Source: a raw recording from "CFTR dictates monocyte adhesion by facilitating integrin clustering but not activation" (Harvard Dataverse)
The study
The authors ask how the chloride channel CFTR, mutated in cystic fibrosis, affects monocyte adhesion and the integrins involved. The collection holds flow-chamber recordings from three experiment days, with or without the chemokine CCL2 and with 0, 10 or 50 µM CFTR inhibitor, so that conditions can be compared.

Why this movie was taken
It is one field of the CCL2 plus 10 µM inhibitor condition (15 September 2022). The cells are monocytes, source not recorded for this assay (human blood monocytes elsewhere in the study). The paper describes a chamber coated with P-selectin and ICAM-1. Inhibitor compound and timing, shear stress and time since perfusion began are unknown; no addition during filming is recorded. 'Rolling' names the assay, not each cell's behaviour. Greyscale is transmitted light with DIC-like relief; integrins are not labelled. Dark bands at top or bottom appear to be channel walls. Flow direction is not recorded (right to left in most recordings). 512 × 512 px, about 0.97 µm per pixel (inferred); 200 frames, 0.3 s apart, 0 to 59.7 s, every third raw frame; no registration or shading correction. The whole image shifts a few pixels between 36 and 39 s, probably a stage or focus adjustment.

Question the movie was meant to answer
How do monocytes move along or stay on the coated surface under flow with CCL2 and 10 µM CFTR inhibitor?

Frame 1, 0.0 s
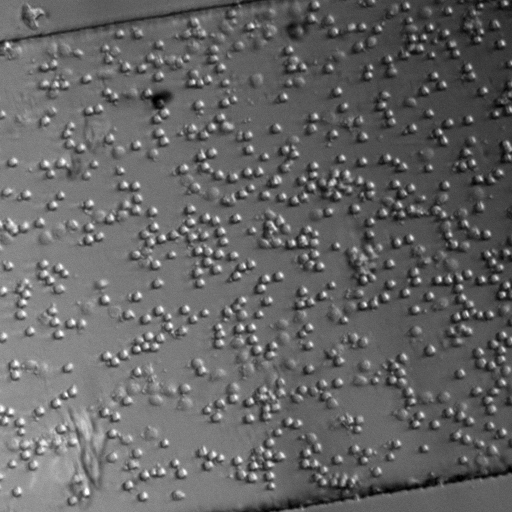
Monocytes patrol by leaving flowing blood, and this chamber isolates the first steps of that exit. P-selectin on the coated surface normally catches PSGL-1 on the cell's microvilli through bonds that form and break within fractions of a second, so a captured cell rolls slowly downstream. CCL2, acting through CCR2, then drives inside-out signalling that switches β2 and α4 integrins toward high affinity. Of these, the β2 integrins LFA-1 and Mac-1 can bind the ICAM-1 here and turn rolling into arrest. The experiment asks whether partly blocking CFTR, a chloride channel, alters that balance; other conditions in the set are needed to judge it.

The surface already carries several hundred monocytes, so much of the capture probably preceded filming. Most are compact, round and high in relief, about 10 µm across, as expected of cells that are rolling or newly arrested and not yet spread. Scattered among them are paler, broader, flatter-looking cells, which may have spread on the substrate, although damaged or out-of-focus cells could look similar. Many cells sit in short chains and clumps, possibly because attached monocytes help capture passing ones, or because they aggregated earlier. One frame cannot separate rolling from firm arrest; displacement over the next seconds will.

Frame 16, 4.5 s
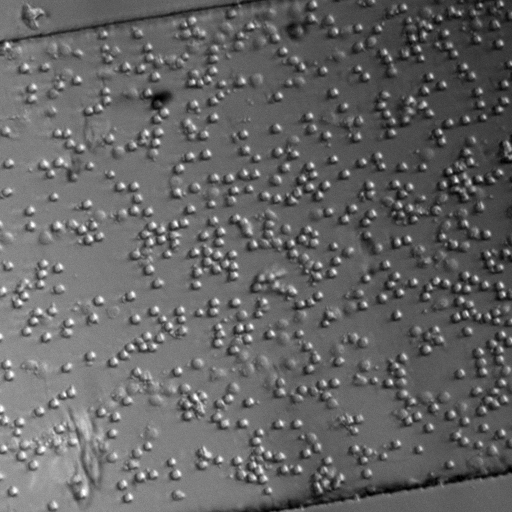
Two kinds of motion now separate, both leftward, which gives the flow direction. Many single monocytes creep about 4-6 µm in 4.5 s, near 1 µm/s, while neighbours stay put. This suggests a mix of firm arrest, probably LFA-1 or Mac-1 holding ICAM-1, and very slow rolling, in which P-selectin bonds, perhaps with partly activated β2 integrins, still turn over. Without labels or a comparison condition, neither bond type nor an inhibitor effect can be assigned.

Loose multicellular clumps travel far faster: one near mid-channel covers roughly 80 µm, about 18 µm/s, and another toward the lower wall moves similarly. A clump reaches higher into the shear flow, so its drag probably outweighs the bonds of its few surface-touching cells. The mid-channel clump brushes through attached monocytes, changes shape and becomes elongated by 4.5 s; cells lie along its wake, though whether it shed or displaced them is unclear. Some clumps noted earlier are therefore moving aggregates, not stable groups formed by local capture.

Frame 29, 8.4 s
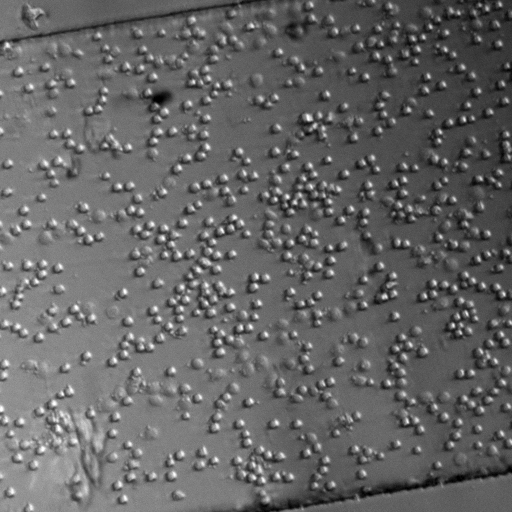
Moving clumps are now braked where they meet attached monocytes. One enters the mid-channel at roughly 75 µm/s, reaches a patch of slow or arrested single cells within about 1.5 s, and slows to about 10 µm/s. By 8.4 s it is a broad, loose raft still inching downstream. The elongated clump from the last note likewise slows among the attached cells just downstream, and their borders become hard to tell apart. The near-wall clump, in contrast, leaves its position, so braking is not universal.

Attached cells may simply obstruct the clump. They may also tether it, for example through L-selectin binding PSGL-1 on neighbouring leukocytes, while flattening puts more of its cells in reach of P-selectin and ICAM-1. This partly revives local capture as a source of groups, and the earlier 18 µm/s was an average that probably hid stop-start motion.

Many single monocytes still creep near 1 µm/s beside stationary ones, so their adhesion has not visibly shifted.

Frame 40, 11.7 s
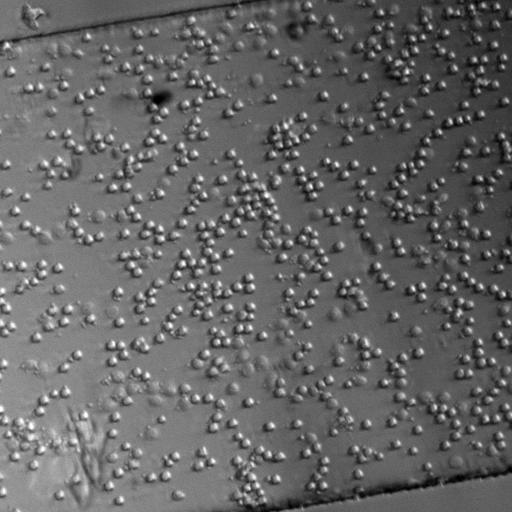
Clumps of monocytes advance in jumps separated by pauses, as expected if groups of bonds hold, fail and re-form together. One clump entering above the mid-channel raft slows beside attached cells and barely moves from 9.0 to 9.6 s. It then breaks loose, covering about 85 µm by 10.5 s, mostly as a blur, before a second patch of attached cells catches it and it stretches into a loose string. Shared drag probably overloads its few surface-touching cells, and stretching may then let more cells touch the coating. A different clump enters behind it and, by 11.7 s, nearly occupies its old place, so similar positions do not mean a stable aggregate.

The raft's dense front keeps inching at about 10 µm/s, while cells at its upstream edge separate from it. These may be shed raft cells or ones already attached.

Many single monocytes still creep near 1 µm/s or stay put despite the passing clumps, so their slow adhesion looks robust.

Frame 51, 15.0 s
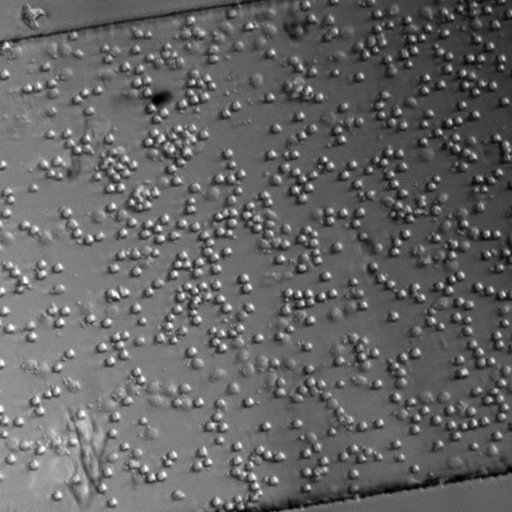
The mid-channel raft now loses its grip unevenly: its mobile core pulls free while other monocytes hold on. By 12.3 s a loose clump has left the downstream side, and by 15.0 s it has travelled roughly 90 µm, about 30 µm/s with changes of pace. An arch of single cells remains near the old site, barely advancing. This fits shedding, with surface-bonded cells outlasting weaker cell-cell contacts, but some of the arch may be earlier-attached cells that the raft had covered.

The next clump repeats the cycle. It slows to about 15 µm/s around 13 s, surges at roughly 50 µm/s, then slows again among attached cells by 15.0 s. The string downstream draws up into a compact cluster and then creeps at only a few µm/s, so its cells probably still cohere.

Single monocytes beside these paths still creep near 1 µm/s or stay put. Retention under flow thus probably depends on each cell's own surface contact, although the bonds and any CFTR effect remain unseen.

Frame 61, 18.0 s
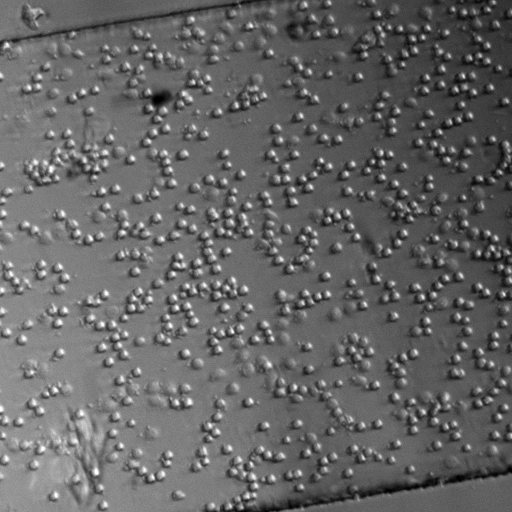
Monocyte clumps now run into one another as well as into attached cells. The loose clump that left the raft keeps moving, covers about 25 µm between 15.0 and 15.6 s, and meets the compact, slowly creeping cluster just downstream. Both leave the spot between 15.9 and 16.2 s, probably together, while a pair of attached cells lying between them stays behind. The larger clump behind stays nearly still until about 16.2 s, surges at roughly 70 µm/s, then slows, and by 18.0 s it almost touches the group ahead. Selectin-PSGL-1 contacts may join them, and the push or drag of the arriving clump may have broken the creeping cluster's hold, but crowding behind a braked group would look similar.

The large clump leaves several monocytes at its stopping place, where they hardly advance over the next 1.5 s. This strengthens the shedding idea, though some may have been attached there earlier. Near the arch, a handful of cells arrives quickly and by 15.6 s has slowed to about 5 µm/s, perhaps because a small group has more surface contacts per unit drag.

Single cells still creep near 1 µm/s or stay put.

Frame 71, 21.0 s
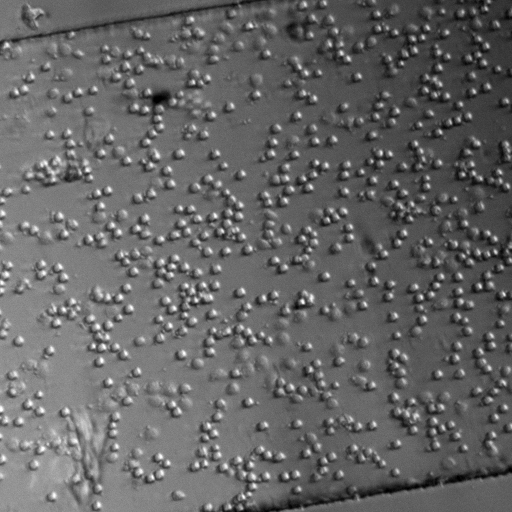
Contact between clumps does not ensure that they travel together. The large clump almost touched the group ahead at 18.0 s, yet by 19.5 s that group has apparently left downstream, while the larger clump advances at under 10 µm/s. It compacts by 20.1-20.4 s, then stretches downstream by 21.0 s, leaving a few slow cells at its upstream edge. This favours crowding, or brief weak tethers, over a firm cell-cell junction. The stretch probably reflects flow pulling on cells without surface contact while those below still hold.

A smaller clump upstream, toward the upper wall, moves at about 16 µm/s until 20.4 s. Its core is blurred and further downstream at 21.0 s, with sharply imaged cells behind it; sudden acceleration is likely, but lift out of focus could look similar. Near the arch, a loose row of cells becomes a denser group, so arriving or creeping cells may pile up behind slower ones.

Many single monocytes still creep near 1 µm/s or stay put.

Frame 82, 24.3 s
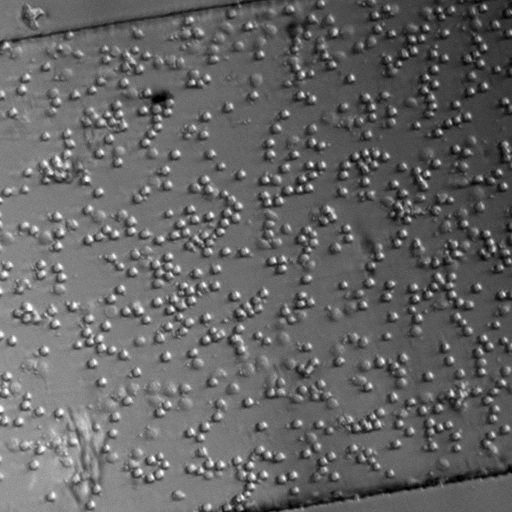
Monocyte groups keep failing and regaining their hold, and one merger now outlasts the contact itself. Near the downstream end, a small group runs into cells just ahead by 21.6 s. They pause together, then leave as one compact clump between 22.2 and 22.8 s, advancing about 30 µm (near 50 µm/s) before almost stopping. So some contacts do cohere, unlike the one at 18.0-19.5 s. The blurred clump near the upper wall probably did accelerate: a new group appears about 80 µm downstream by 21.6 s, then slows and opens into separate cells, as if recaptured. The large stretched clump loses its leading part by 21.6 s, while the rest moves only a few µm/s, consistent with rear cells holding the surface.

Compact single monocytes still creep at roughly 1-2 µm/s or stay put. Many paler, flat-looking cells hardly move, which argues against free, out-of-focus cells and fits spreading and firm adhesion, although damaged, stuck cells would look similar.

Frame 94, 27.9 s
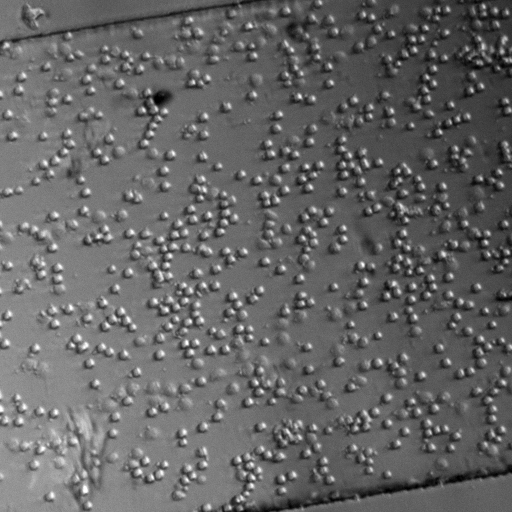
Aggregated monocytes can override attached neighbours, and a clump can also brake beyond them. Near the lower wall, one clump crosses a row of attached cells at roughly 50-65 µm/s between about 24.9 and 26.7 s, yet most of the row stays behind. The clump slows most after clearing it, to about 20 µm/s by 27.9 s, where its cells look separately resolved. Obstruction by attached cells is therefore not always the main brake; the clump probably tumbled or settled so that more of its own cells reached the coating, though lingering cell-cell tethers remain possible.

Upstream of mid-channel, small groups arrive and open into slow single cells by 26.7-27.9 s, again as if recaptured. The dense cluster near the downstream end leaves by about 26 s, and several slow cells occupy its place, either shed or previously attached. A new loose aggregate enters near the upper wall by 27.3 s and has already slowed.

Single monocytes still creep near 1 µm/s or stay put.

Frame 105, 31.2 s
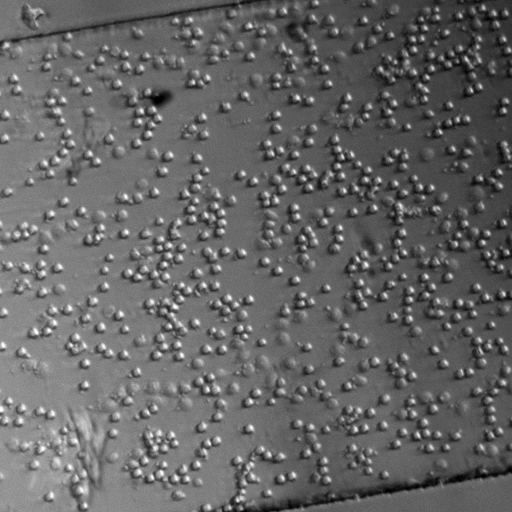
Cell-cell cohesion now lets a monocyte clump remodel without breaking up, and attached cells in its path are not always spared. Near the lower wall, the clump that had slowed to about 20 µm/s creeps until 29.1 s, jumps nearly 30 µm in 0.3 s, pauses beside an attached row, then accelerates to about 60 µm/s by 31.2 s. It changes shape repeatedly but stays a group of roughly ten cells, so the cells probably pivot around contacts that outlast its surface bonds. It meets a nearly stationary pair around 30.6 s, and by 31.2 s the pair's site is empty. The pair was probably dislodged or incorporated, which limits the earlier idea that single-cell adhesion withstands passing clumps. A few cells in the wake may be shed.

Just above, four or five cells leave attached neighbours and travel near 15 µm/s. The upper-wall aggregate also advances, spreading as some cells lag. Away from these paths, singles still creep at about 1-2 µm/s or stay put.

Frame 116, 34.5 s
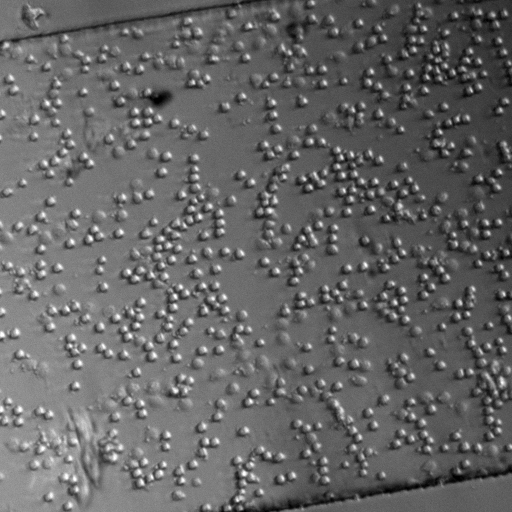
Recapture holds most small monocyte groups in this interval, while one large aggregate escapes it. In mid-channel, a five- or six-cell cluster meets a short row of slow cells and unfolds by 33.0 s into a curved line, mostly still present at 34.5 s. The original three cells creep only about 1 µm/s, so this small group did not dislodge them. Just above, four or five cells jump roughly 20 µm between 31.8 and 32.4 s, then lodge against attached neighbours. Opening lets more cells hold the coating themselves, and attached cells probably act as anchors, by tethering through L-selectin and PSGL-1 or by simple obstruction.

The larger aggregate pauses against a small attached group at 33.6 s, starts to blur at 33.9 s, and by 34.2 s most of it is a smear about 80 µm farther on, near 270 µm/s; by 34.5 s it can no longer be found. Most of its surface bonds have probably failed, so that it left the field or lifted out of focus. Several cells remain with the attached group, either shed or caught there.

Near the lower wall, the clump that reached about 60 µm/s slows to an average near 14 µm/s while staying compact, so opening is not required for braking. It leaves several cells behind, either shed or attached earlier. Most single cells still creep or stay put.

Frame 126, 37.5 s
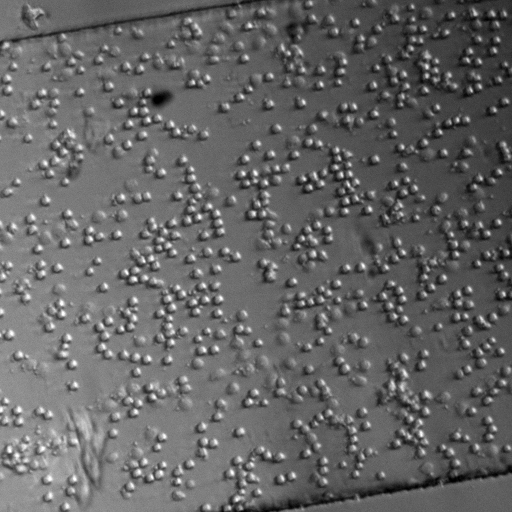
Two monocyte groups break loose almost in turn and are caught close together near the lower wall, so rolling clumps can pile up into one long chain. A large aggregate newly arrived upstream drifts at about 20 µm/s until 36.6 s, covers roughly 35-40 µm in the next 0.3 s as a smear, then slows as it reaches a cluster of four or five slow cells downstream. Just below, a looser group surges about 45 µm between 36.0 and 36.6 s and brakes against attached cells. By 37.5 s the two look continuous and individual borders are lost. They may be tethered, but crowding on shared anchors would look the same. Several cells lag behind, either shed or previously attached.

Above them, three or four monocytes jump about 30 µm between 35.4 and 36.0 s, then slow to about 10 µm/s, leaving most of their neighbours in place. Detachment is therefore local, probably set by each group's surviving bonds and drag. Most single cells still creep or stay put.

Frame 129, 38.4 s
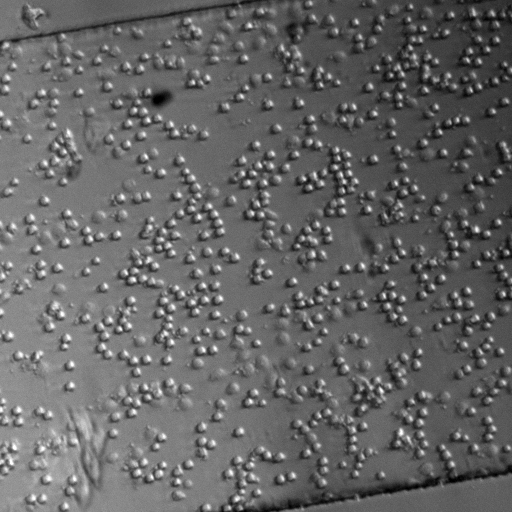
The pile-up near the lower wall now breaks apart. Its core pulls away downstream at about 30 µm/s between 37.5 and 38.4 s, while a short upstream row lags and most of the cells nearest the wall stay behind, leaving a clear gap. The "one long chain" of the last note was therefore at least partly crowded neighbours, not one cohesive aggregate. Bonds probably failed first in the core, where stacked cells share drag over few surface contacts. The core bunches up as it advances, and some lagging cells still touch its upstream edge, so tethers may persist there.

In mid-channel, a compact group of about four cells opens into separately resolved cells while advancing only a few µm. They probably pivot downward, so that more of them reach P-selectin and ICAM-1. Toward the upper wall, a short chain moves about 20 µm and regroups beside attached cells.

Most single monocytes still creep or stay put.

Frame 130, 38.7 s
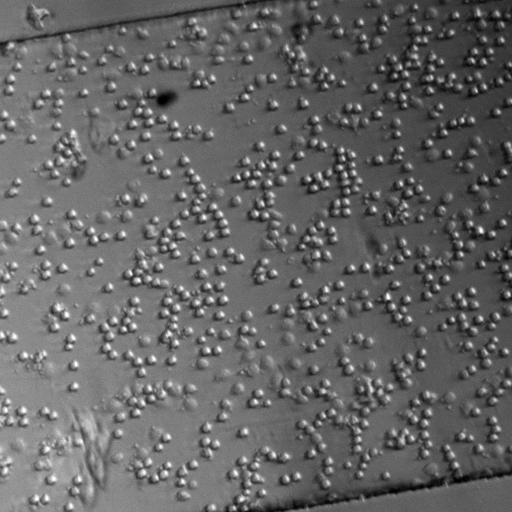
Adhesion changes only locally in these 0.3 s. Nearly all monocytes appear to shift about 5 µm upstream, but the channel wall and fixed debris shift with them, so the stage moved; no cell crawled against the flow. At 1 µm/s, creep over this interval is too small to resolve.

Relative to their neighbours, monocytes in one clump near the lower wall advance roughly 8-9 µm, close to 30 µm/s, and become more separately resolved. A small gap opens between them and the column of cells just upstream, so any tethers there probably let go or were only crowding. A second clump slightly farther from the wall moves more slowly, around 10 µm/s, while its cells rearrange, probably pivoting as some hold the coating.

In mid-channel, one monocyte apparently slips about 8 µm and ends against or partly over its downstream neighbour, which stays put. A single cell can thus also lose its bonds abruptly and be stopped by an attached one, although tethering and simple obstruction look alike.

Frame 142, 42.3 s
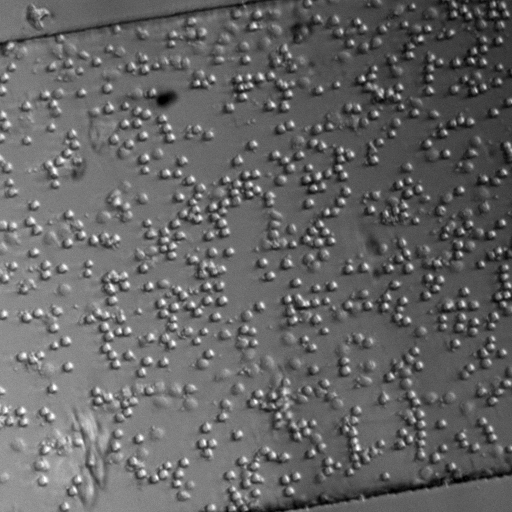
Brief rolling releases now end in recapture at several places. Near the lower wall, a clump of perhaps 15-20 monocytes advances at roughly 40 µm/s until about 40.5 s, then stops almost completely against a triad of slow cells. It stays there until 41.7 s, then edges on at about 20 µm/s and draws into a string while the triad holds. Attached cells may anchor it, or the pause may let more of its own cells bond to the coating; slow stretching suggests that some cells hold while others are pulled.

In mid-channel, part of a compact four-cell group slips about 25 µm between 39.3 and 39.9 s and lodges against a neighbouring pair, leaving others behind, so its cohesion was partial. Farther downstream, a tight group holds until 41.1 s, jumps roughly 20 µm by 41.7 s, then barely moves. Other cells close up behind the arch, making a denser band.

Many singles still creep at 1-2 µm/s, and most flat-looking cells stay put.

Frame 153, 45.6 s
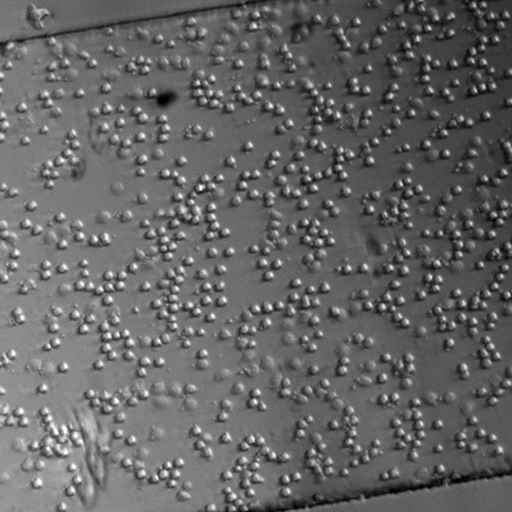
A monocyte clump near the lower wall now goes from partial hold to almost unrestrained motion, then regains grip. The string stretched against the triad gives way: its core travels about 80 µm by 42.6 s, near 270 µm/s and as fast as the aggregate that vanished around 34.2 s. That shared peak may be close to what the flow allows a clump with few or no surface bonds. It drops to about 40 µm/s as it overruns a four-cell group, then covers another 60 µm by 43.5 s, near 100 µm/s. It draws into a rounded mass, so cell-cell contacts probably outlast most surface bonds, then brakes to roughly 15-20 µm/s by 43.8 s and continues at 25-40 µm/s. The triad and the four-cell group both stay, so even a fast clump need not dislodge firmly held neighbours.

In mid-channel, a tight cluster edges on, speeds up to nearly 20 µm/s, then unfolds by 45.6 s into a column among attached cells. Toward the upper wall, one group slips about 35 µm, joins slow cells and holds. Each probably gains surface contacts by opening or lodging. Most singles still creep or stay put.

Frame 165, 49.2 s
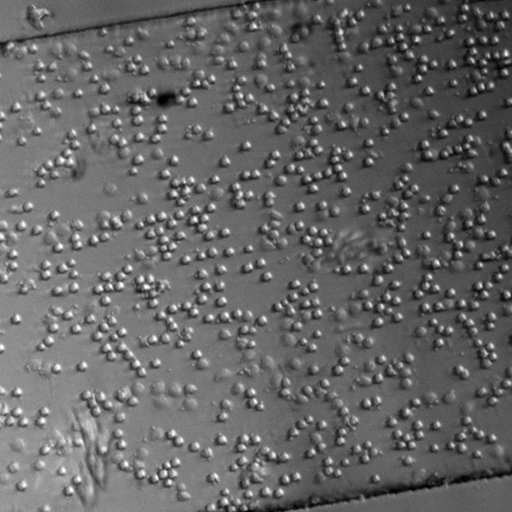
Monocyte clumps again alternate between weak hold and sudden release, and a held group need not stay open. A large aggregate entering mid-channel by 47.4 s drifts at roughly 20-30 µm/s among attached cells, then travels about 80 µm between 48.9 and 49.2 s, near 270 µm/s, again the peak reached by earlier freed clumps. It now appears as a smear, probably from speed, although lift off the surface could add blur. Many attached neighbours along its path remain, consistent with firmer bonds of their own.

Part of the mid-channel column slips about 15-20 µm by 46.2 s and closes into a compact cluster, which then creeps at only about 2 µm/s. Opening is therefore neither lasting nor required for hold; a few strongly bonded cells may suffice. Just above, the dense band sheds cells that jump about 30 µm, then slow into a row. The fast near-wall clump slows to about 10 µm/s, then leaves by 48.0 s, with several cells behind.

Most singles still creep or stay put.

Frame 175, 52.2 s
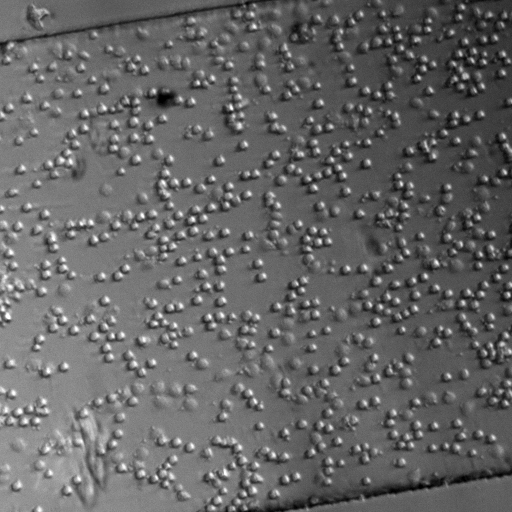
A large aggregate of monocytes now clears attached cells from its path, so high load on shared contacts can defeat established adhesion. It nearly stalls from 49.2 to 49.5 s, jumps about 80 µm by 49.8 s, again near 270 µm/s, and another 70 µm by 50.1 s. Its cells are briefly resolved at 49.8 s, so it moves in bursts even at this pace. It then brakes to an average near 45 µm/s until 51.0 s on reaching a clump and slow single cells. By 51.6 s, roughly ten of these cells are missing and only a few singles remain. They were probably swept up through tethers or knocked loose, which limits the earlier idea that fast clumps spare firmly held neighbours. A row beside its path does stay, so the effect is local. The aggregate slows again at the downstream edge by 52.2 s.

In mid-channel, the creeping compact cluster opens into a column while advancing about 20 µm. Toward the upper wall, a group slips downstream and gathers against slow cells. Most singles elsewhere still creep or stay put.

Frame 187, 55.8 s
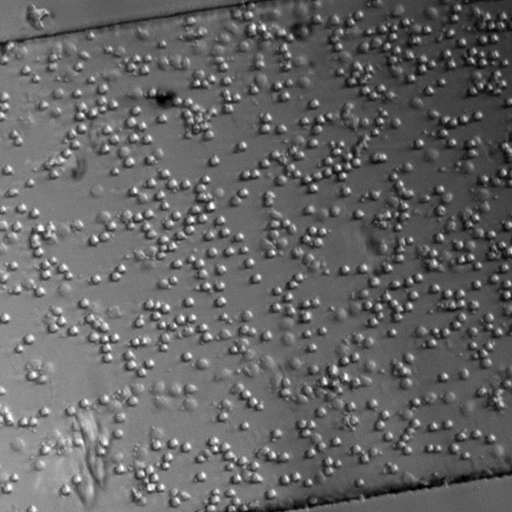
Recapture now dominates: monocyte groups carried in by the flow lose speed once they are among attached cells, probably as more of their own cells form P-selectin or integrin bonds. Toward the upper wall, a cluster travels at about 25-30 µm/s from 54.0 to 55.2 s, then almost stops. Farther downstream, a column starts near 20 µm/s, draws together against three or four slow cells and ends below 10 µm/s. In the lower half, another clump slows from nearly 20 to about 4 µm/s by 55.8 s.

Release still interrupts hold, and here a lone cell shows it. In mid-channel, one monocyte blurs at 54.9 s, covers about 30 µm between 54.6 and 55.2 s and stops beside attached neighbours, so sudden bond failure and recapture do not require a clump. The small group next to it then slips only about 10-15 µm by 55.8 s and bunches up. Upstream, a short chain slows until 55.2 s, then part of it draws out as a thin slanted line toward a dense group. Neighbouring cells may be tethering it, though motion blur could contribute.

The large, fast aggregate has left the field by 52.8 s. Most singles still creep or stay put.

